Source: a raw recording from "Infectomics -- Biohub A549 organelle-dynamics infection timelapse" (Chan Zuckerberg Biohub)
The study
Live A549 human lung adenocarcinoma cells carrying a fluorescent organelle reporter are filmed over many hours by light-sheet fluorescence and label-free microscopy (Mantis), uninfected or infected with Zika or dengue virus. The collection was made to follow organelle dynamics during infection.

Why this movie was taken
It is one of 12 uninfected control fields (wells B1 and B4) for comparison with dengue-infected fields (MOI 5); no virus or vehicle was added. Top panel: fluorescence, green = SEC61B (endoplasmic reticulum). A magenta viral sensor is listed, but this well shows only background there, so its cells appear to lack it. Bottom panel: label-free phase of the same field, one plane. 50 frames, 26.6 min apart, from 3.5 to 25.24 h after the other wells were infected; 0.182 µm per pixel. Frames 4, 15, 32 and 43-44 are empty and shown black. Fluorescence is a projection that may not span the full cell depth, reduced in size, with gamma 0.7 and fixed contrast; the brightest parts can saturate. Bleaching, drift and focus are not corrected. Fields of one well can overlap. The field was not chosen for any event.

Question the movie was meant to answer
Without virus, how do the endoplasmic reticulum signal and the shape, position and number of cells behave over about 22 h, if they change at all?

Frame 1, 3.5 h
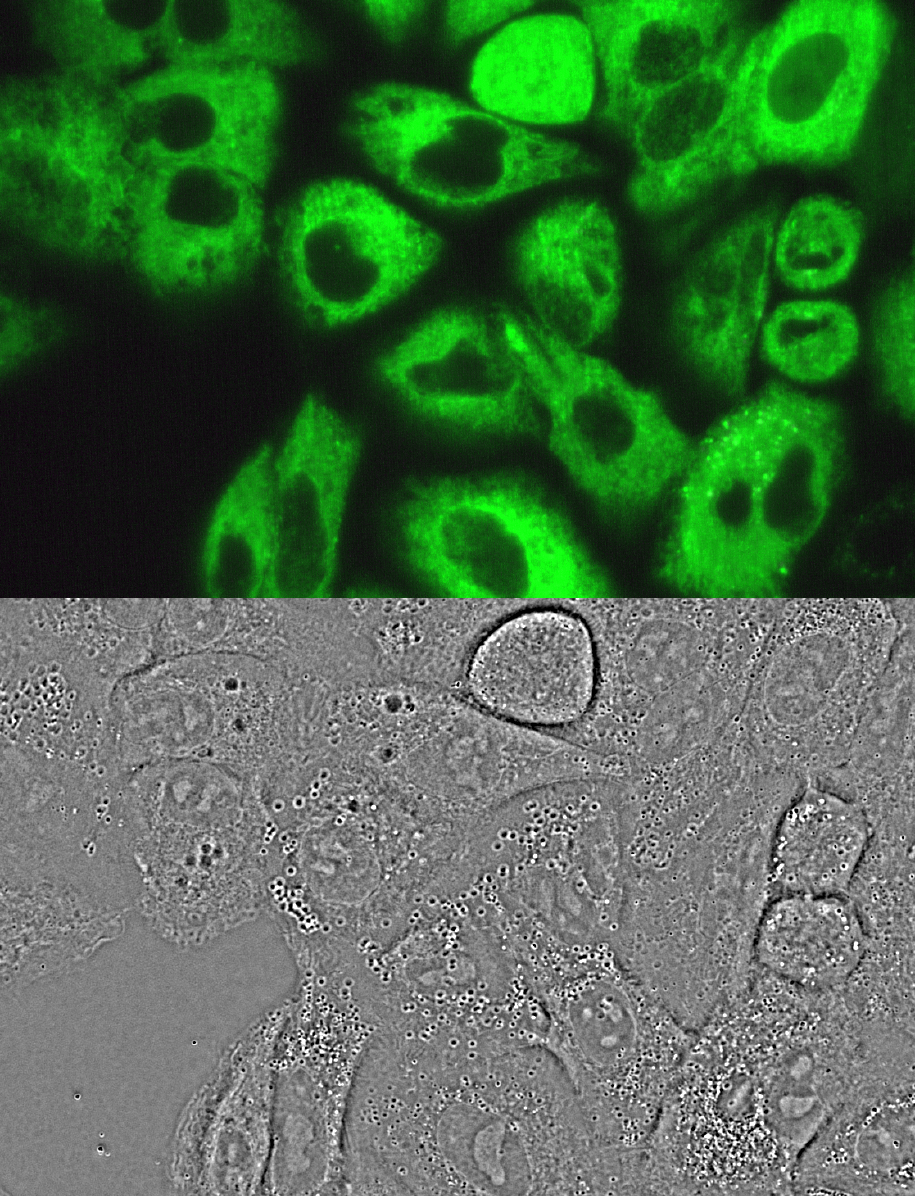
These A549 cells, an epithelial lung cancer line, carry a reporter on SEC61B, a subunit of the channel through which new proteins enter the endoplasmic reticulum (ER). The ER is continuous with the nuclear envelope and spreads outward as sheets and tubules, making secretory and membrane proteins, lipids and calcium stores. Dengue and Zika viruses remodel this membrane to replicate, so this uninfected field asks how much ER and cell behaviour changes through growth, migration and division alone.

Most cells are now spread and in interphase. Their ER is dense around dark, reporter-excluding nuclei, and phase shows nucleoli inside them. The ER thins outward, and phase reveals flat cell margins reaching beyond the obvious SEC61B signal, where ER is probably sparse or outside the projected depth. Brightness differs between neighbours, probably reflecting reporter expression and cell thickness. One cell near the lower right carries bright SEC61B puncta and two nuclear-sized voids, so it may be binucleate. Many cells hold refractile granules, possibly lipid droplets or lamellar bodies.

Two small, rounded neighbours with facing, bar-shaped ER-free zones are probably daughters finishing division. A larger round cell, filled with signal and lacking a clear nucleus, may be entering mitosis or detaching. Open substrate leaves room to spread.

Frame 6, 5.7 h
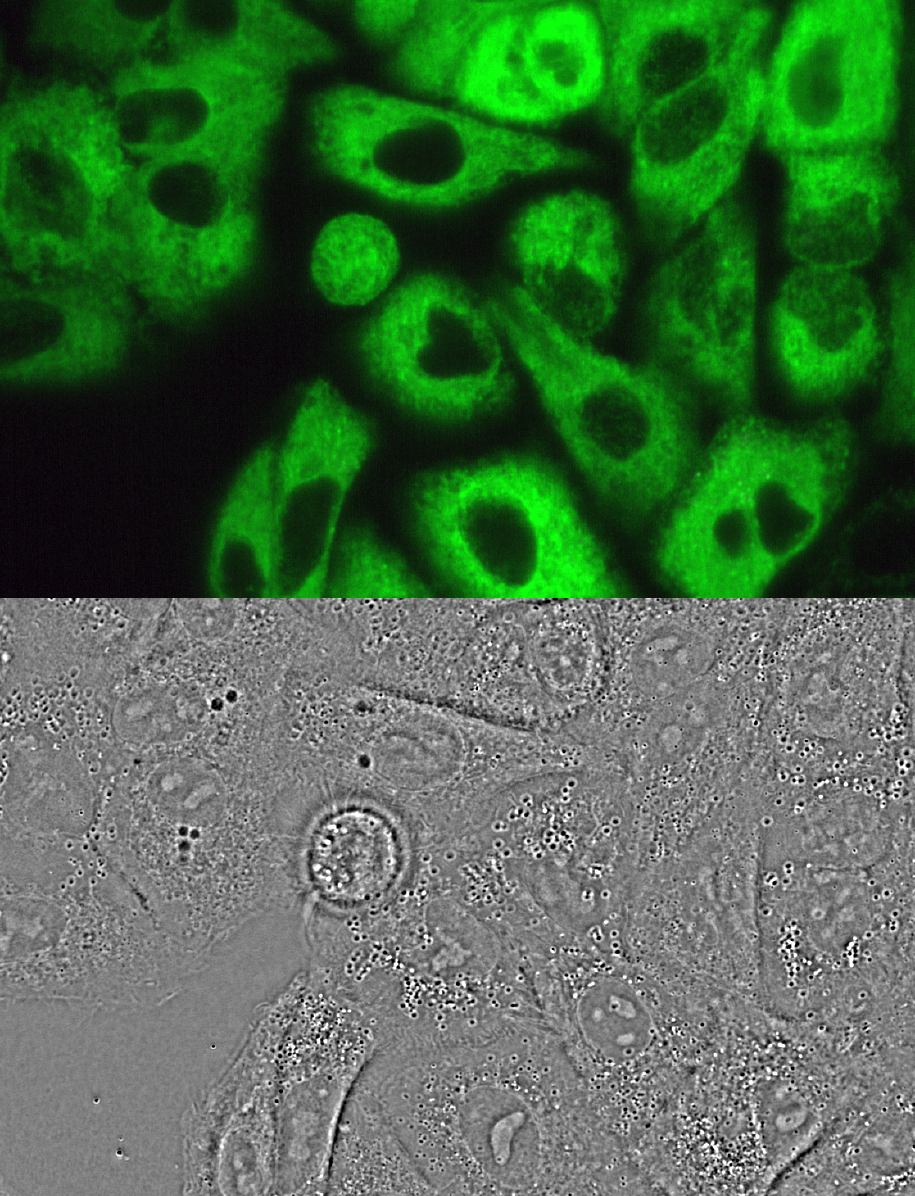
Division is reshaping cells and their ER without virus. The large rounded cell noted earlier was mitotic, not detaching: it became a tight sphere by 3.9 h and two abutting daughters by 4.4 h. By 5.3 h they had flattened enough to lose most of their bright phase outline, and SEC61B was again excluded from nucleus-like regions. Their shared border is hard to resolve, but their strong signal probably reflects ER still packed into thick cytoplasm.

The earlier daughter pair is further along. Their bar-shaped ER-free zones widened first into indented nuclei, both clearly two-lobed at 4.4 h, and look rounder by 5.7 h. Decondensing chromatin and an envelope that imports protein and gains ER membrane would explain this, so a lobed nucleus can be a passing stage of reassembly here. The cells spread and lost their bright phase rims by 3.9 h.

A spread cell near the open substrate contracted to a triangle by 5.3 h and a sphere by 5.7 h. It has lost its clear nuclear void and left thin retraction fibres, so it is probably entering mitosis, though early detachment remains possible. Bright puncta in the possibly binucleate cell have faded.

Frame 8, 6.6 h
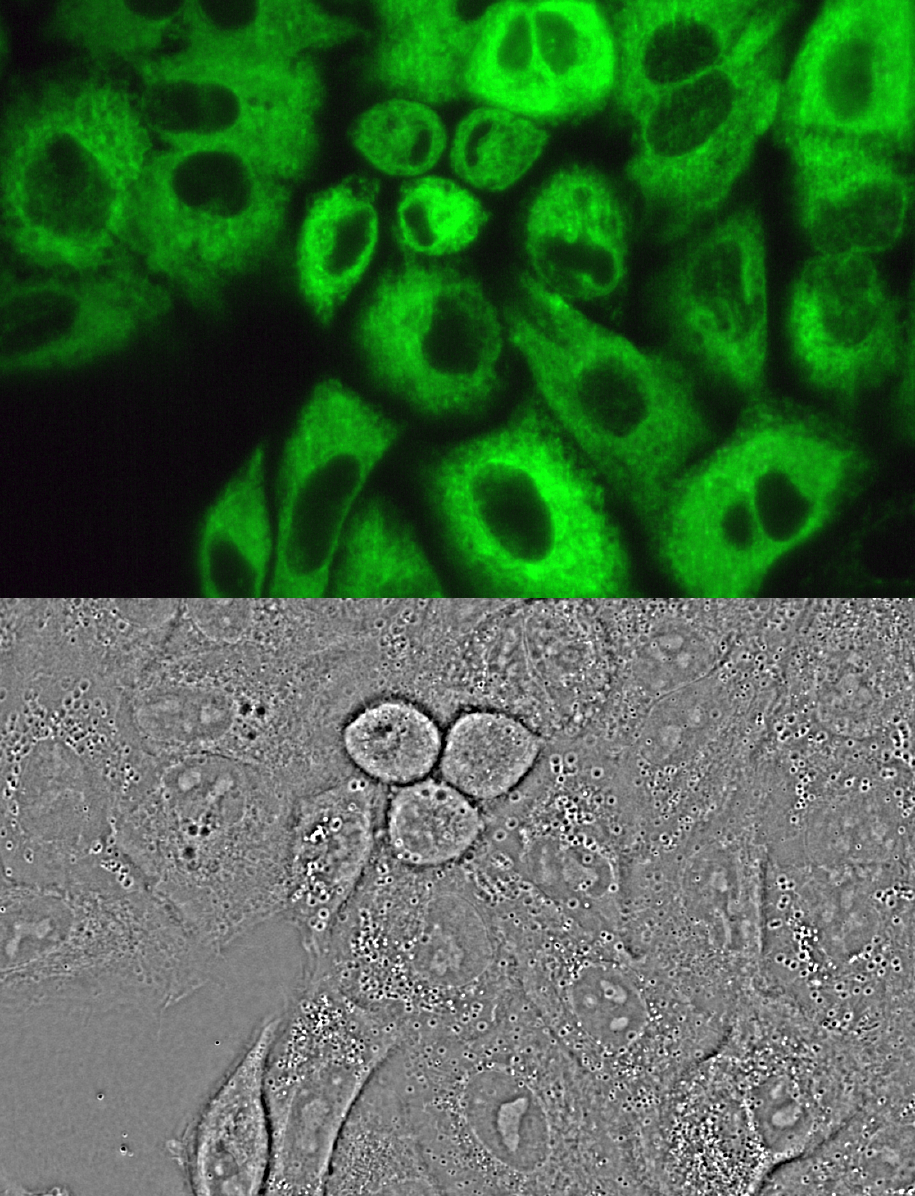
Two neighbours complete mitosis within an hour, so division alone is reshaping ER and raising cell number in this uninfected field. The sphere seen at 5.7 h was mitotic, not detaching: by 6.2 h it had become two cells with ER-free nuclei. Its daughters respread unequally. One flattened and elongated, while its sister remains thick and phase-bright at 6.6 h, probably because adhesion is re-established at different rates.

The spindle-shaped cell above them moved faster still. It was spread with an intact nuclear void at 5.7 h, rounded into an oval by 6.2 h, and was two daughters by 6.6 h. At 6.2 h its ER surrounded an irregular central void crossed by thin strands, probably the chromosomes and spindle; in other human cells the mitotic spindle sits in a zone that excludes SEC61B (PMC9066052). Narrow nuclear zones now face each other in its daughters.

The earlier bright pair now shows two larger, smooth nuclei separated by a thin SEC61B-positive line within what looks like one rounded outline. A cleft separated these daughters at 4.4 h, so they may be two tightly pressed cells; a furrow that later regressed remains possible.

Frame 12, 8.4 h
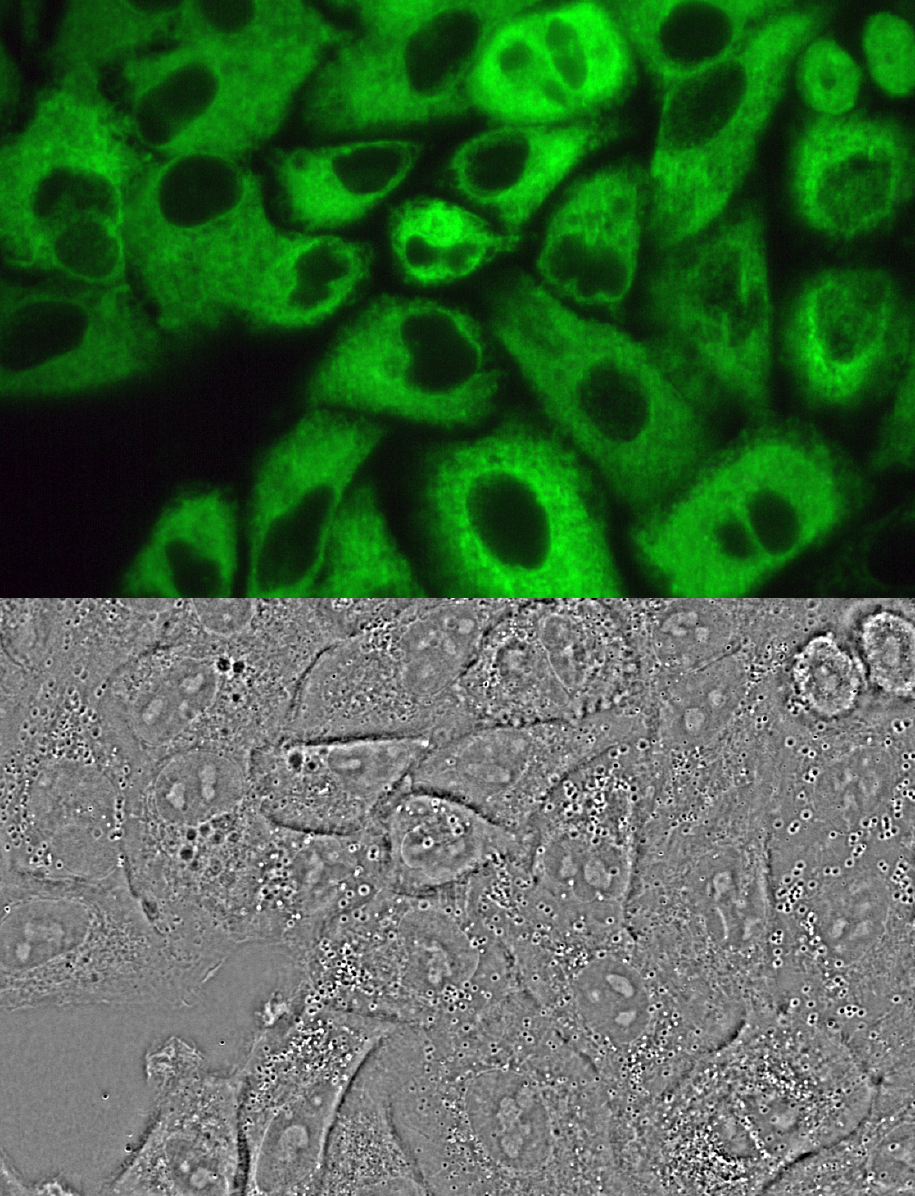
Newly divided cells are rebuilding interphase shape while another cell divides, so the uninfected population keeps growing. The upper daughter pair spread in opposite directions from 7.0 h, joined at a phase-bright point that is probably the midbody bridge. Their nuclei stayed near this contact while dense ER filled the far side of each cell, probably because cytoplasm follows the spreading edges. By 8.4 h both were flat and angular.

The slower sister from the other division has started to flatten, but its nucleus is now deeply two-lobed. Its sister's nucleus is also indented, so ER-rich cytoplasm or cytoskeleton may be pressing on still-expanding nuclei.

At the upper right, a spread cell had contracted and lost its clear nuclear void by 7.9 h; two small, phase-bright cells occupy its place at 8.4 h, almost certainly its daughters.

The bright pair still shows one outline and now a third, small ER-free zone, perhaps a nuclear lobe, micronucleus or vacuole. It points to an irregular nucleus but does not tell whether the pair is one cell or two.

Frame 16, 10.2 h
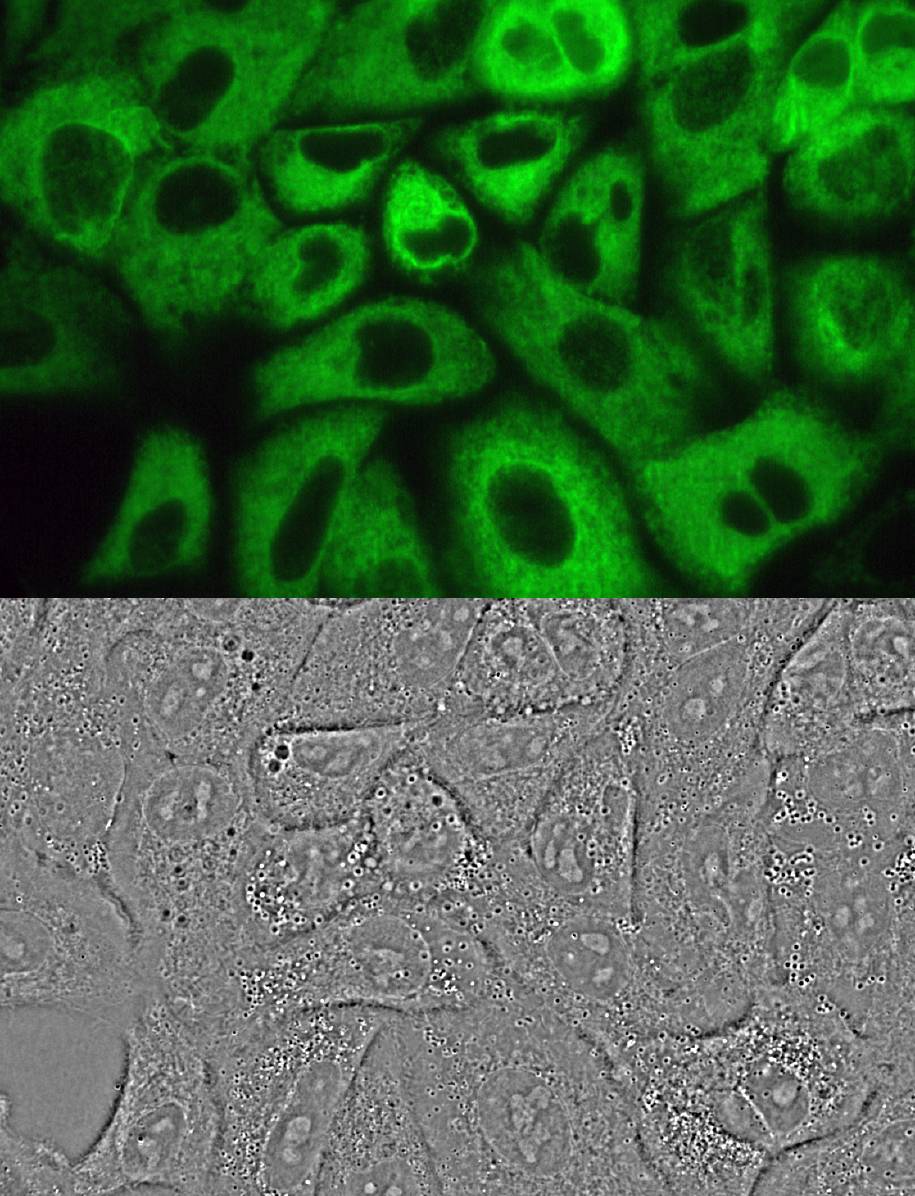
The population is between divisions here: no cell newly rounds up, and growth gives way to respreading and filling open substrate. The upper-right daughters stayed rounded through 8.8 h, began flattening by 9.3 h, and by 10.2 h are spread, with larger ER-free nuclei. Flattening is therefore quick once it starts, probably as adhesion and actin-driven protrusion overcome cortical tension.

Cells beside the gap advanced into it with thin margins, and the bare substrate in view shrank by about half, from roughly 750 to 350 µm². The central cell stretched toward it.

The slower sister has flattened, losing its bright phase rim, but its nucleus stays bean-shaped around a dense SEC61B-rich mass. An organelle-rich centrosomal region may be indenting it. In the cell to its right, the nucleus has become scalloped. A separate small ER-free zone in that cell resembles one seen there at 3.9-4.4 h, so it may be a recurring nuclear lobe or a vacuole.

The bright pair's third ER-free zone has faded to a faint patch beside the left nucleus, and the right nucleus pinched into two lobes at 9.3 h. Their nuclear outlines are still changing, or different nuclear levels are coming into focus.

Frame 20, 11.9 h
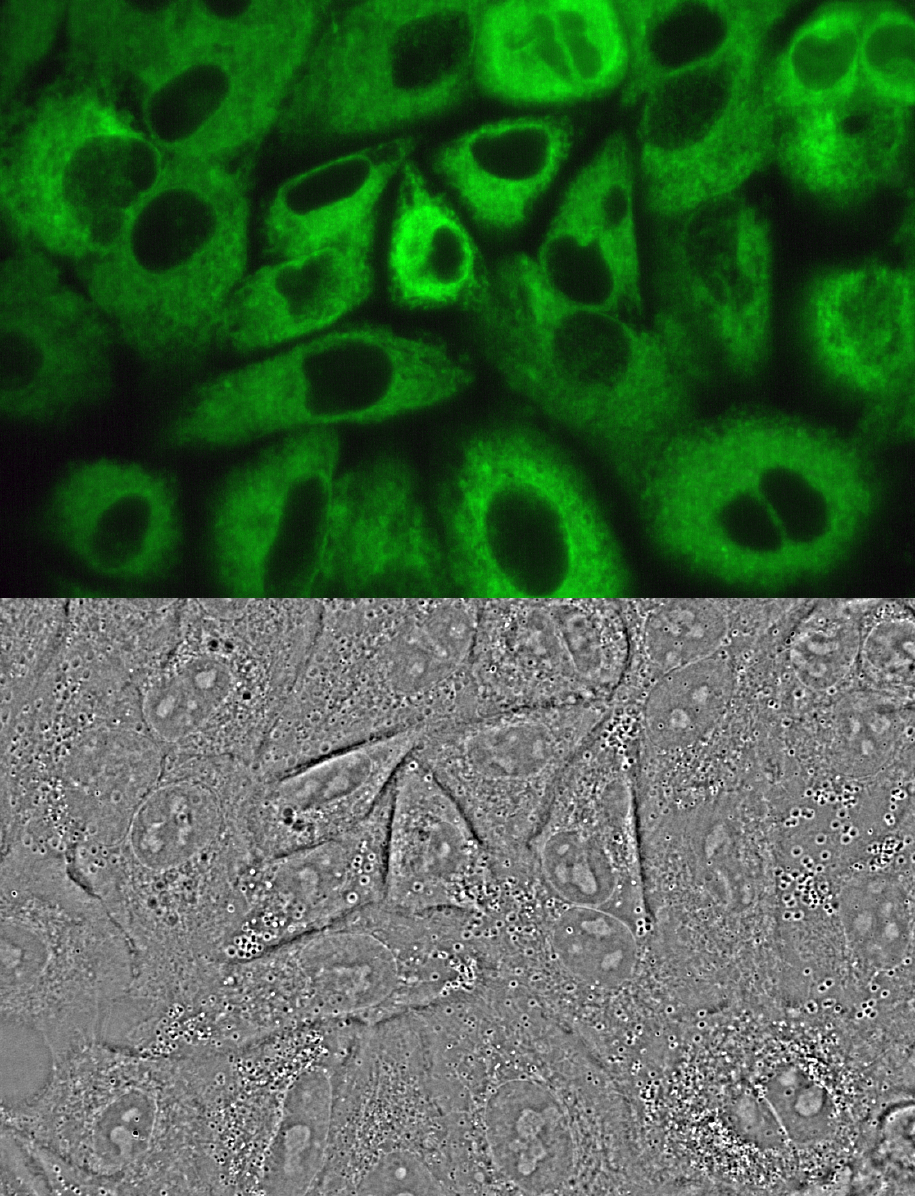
Spreading and migration dominate again, and no division is seen in this interval. The cells around the gap have covered nearly all of the bare substrate in view, leaving about 60 µm² of the 350 µm² open at 10.2 h and continuing an advance that began before 8 h. The central cell extends toward the gap, its ER filling the lengthening front and its nucleus following. The notch on the leading side of this nucleus probably marks a centrosomal, organelle-rich region. The lower-left cell broadens from a triangle, and its ER redistributes evenly around the nucleus.

The slower sister's nucleus has changed from bean-shaped to compact and oval as the cell became triangular, so its indentation was reversible; its sister's nucleus remains irregular. In the cell to the right, the small ER-free zone persists, favouring a stable nuclear lobe, micronucleus or vacuole over a passing fold.

In the bright pair, the left nucleus now shows several lobes where it was round at 9.3 h, and the right one has a waist.

The lower-right cell takes on a rounder ER outline but keeps two abutting nuclei in what looks like one cytoplasm, supporting the binucleate reading. A small SEC61B-positive ring within a nuclear void on the left, clearest from 10.6 to 11.5 h, coincides with a dense granule, probably pressing on the nuclear envelope.

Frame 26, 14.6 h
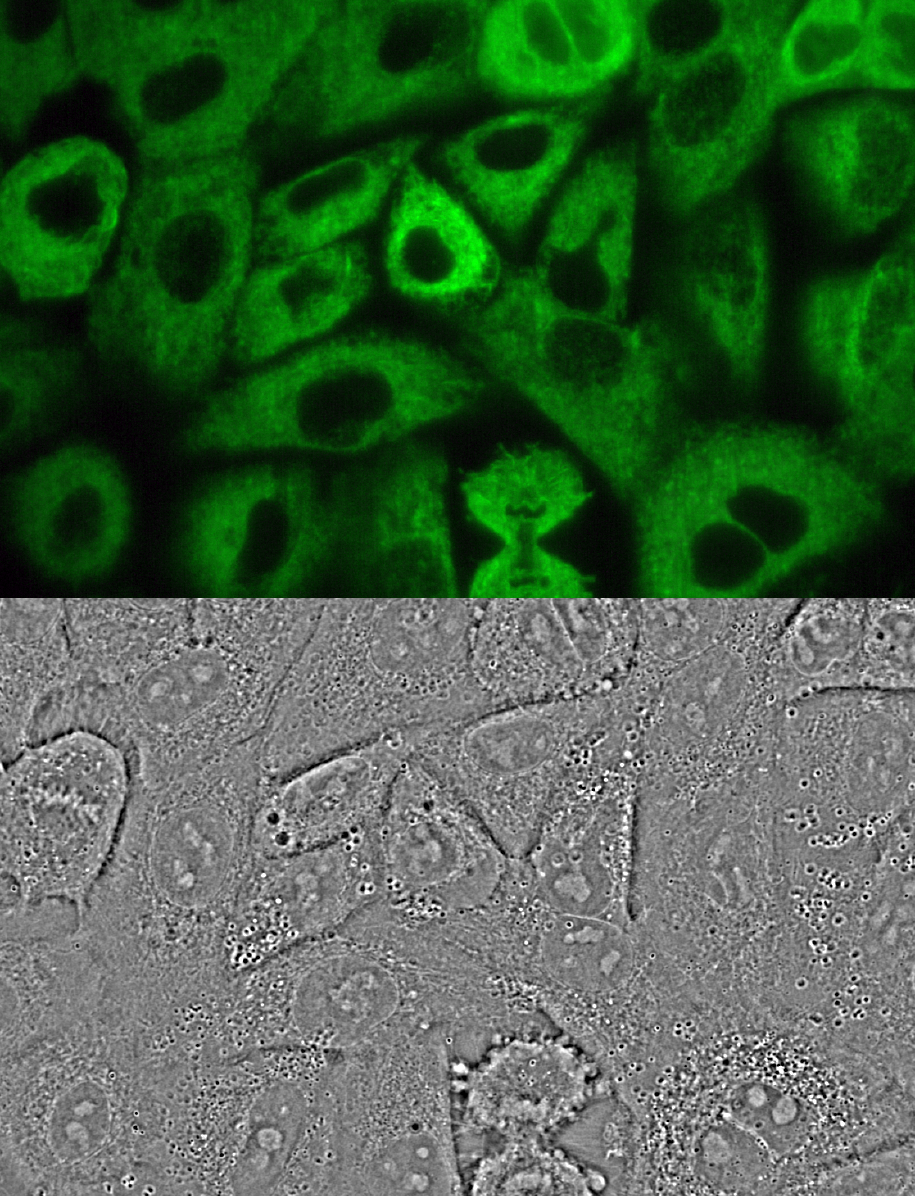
Mitosis has returned after the lull, with two cells entering it close together. The large lower-central cell kept a smooth nuclear void until 13.7 h. By 14.1 h it had contracted and its void had broken into small patches in a coarse ER mesh, and by 14.6 h a deep furrow pinches it into two daughters. Cortical contraction at the equator probably drives this, while blebs at the margins suggest pressure escaping through weaker cortex. ER enters both halves and the neck, so each daughter inherits membrane directly.

The far-left cell rounded between 14.1 and 14.6 h. Its irregular central ER-free zone matches a bar in phase, probably a metaphase plate. Before mitosis its large nucleus was indented and changed outline repeatedly, becoming a smooth oval only by 14.1 h. Its right neighbour, whose nucleus held the SEC61B ring, stays in interphase with a round nucleus.

The slower sister's nucleus shifted across the cell as dense ER moved to the opposite side. In its right neighbour, the small ER-free zone now stretches toward the main nucleus, favouring a lobe over a micronucleus.

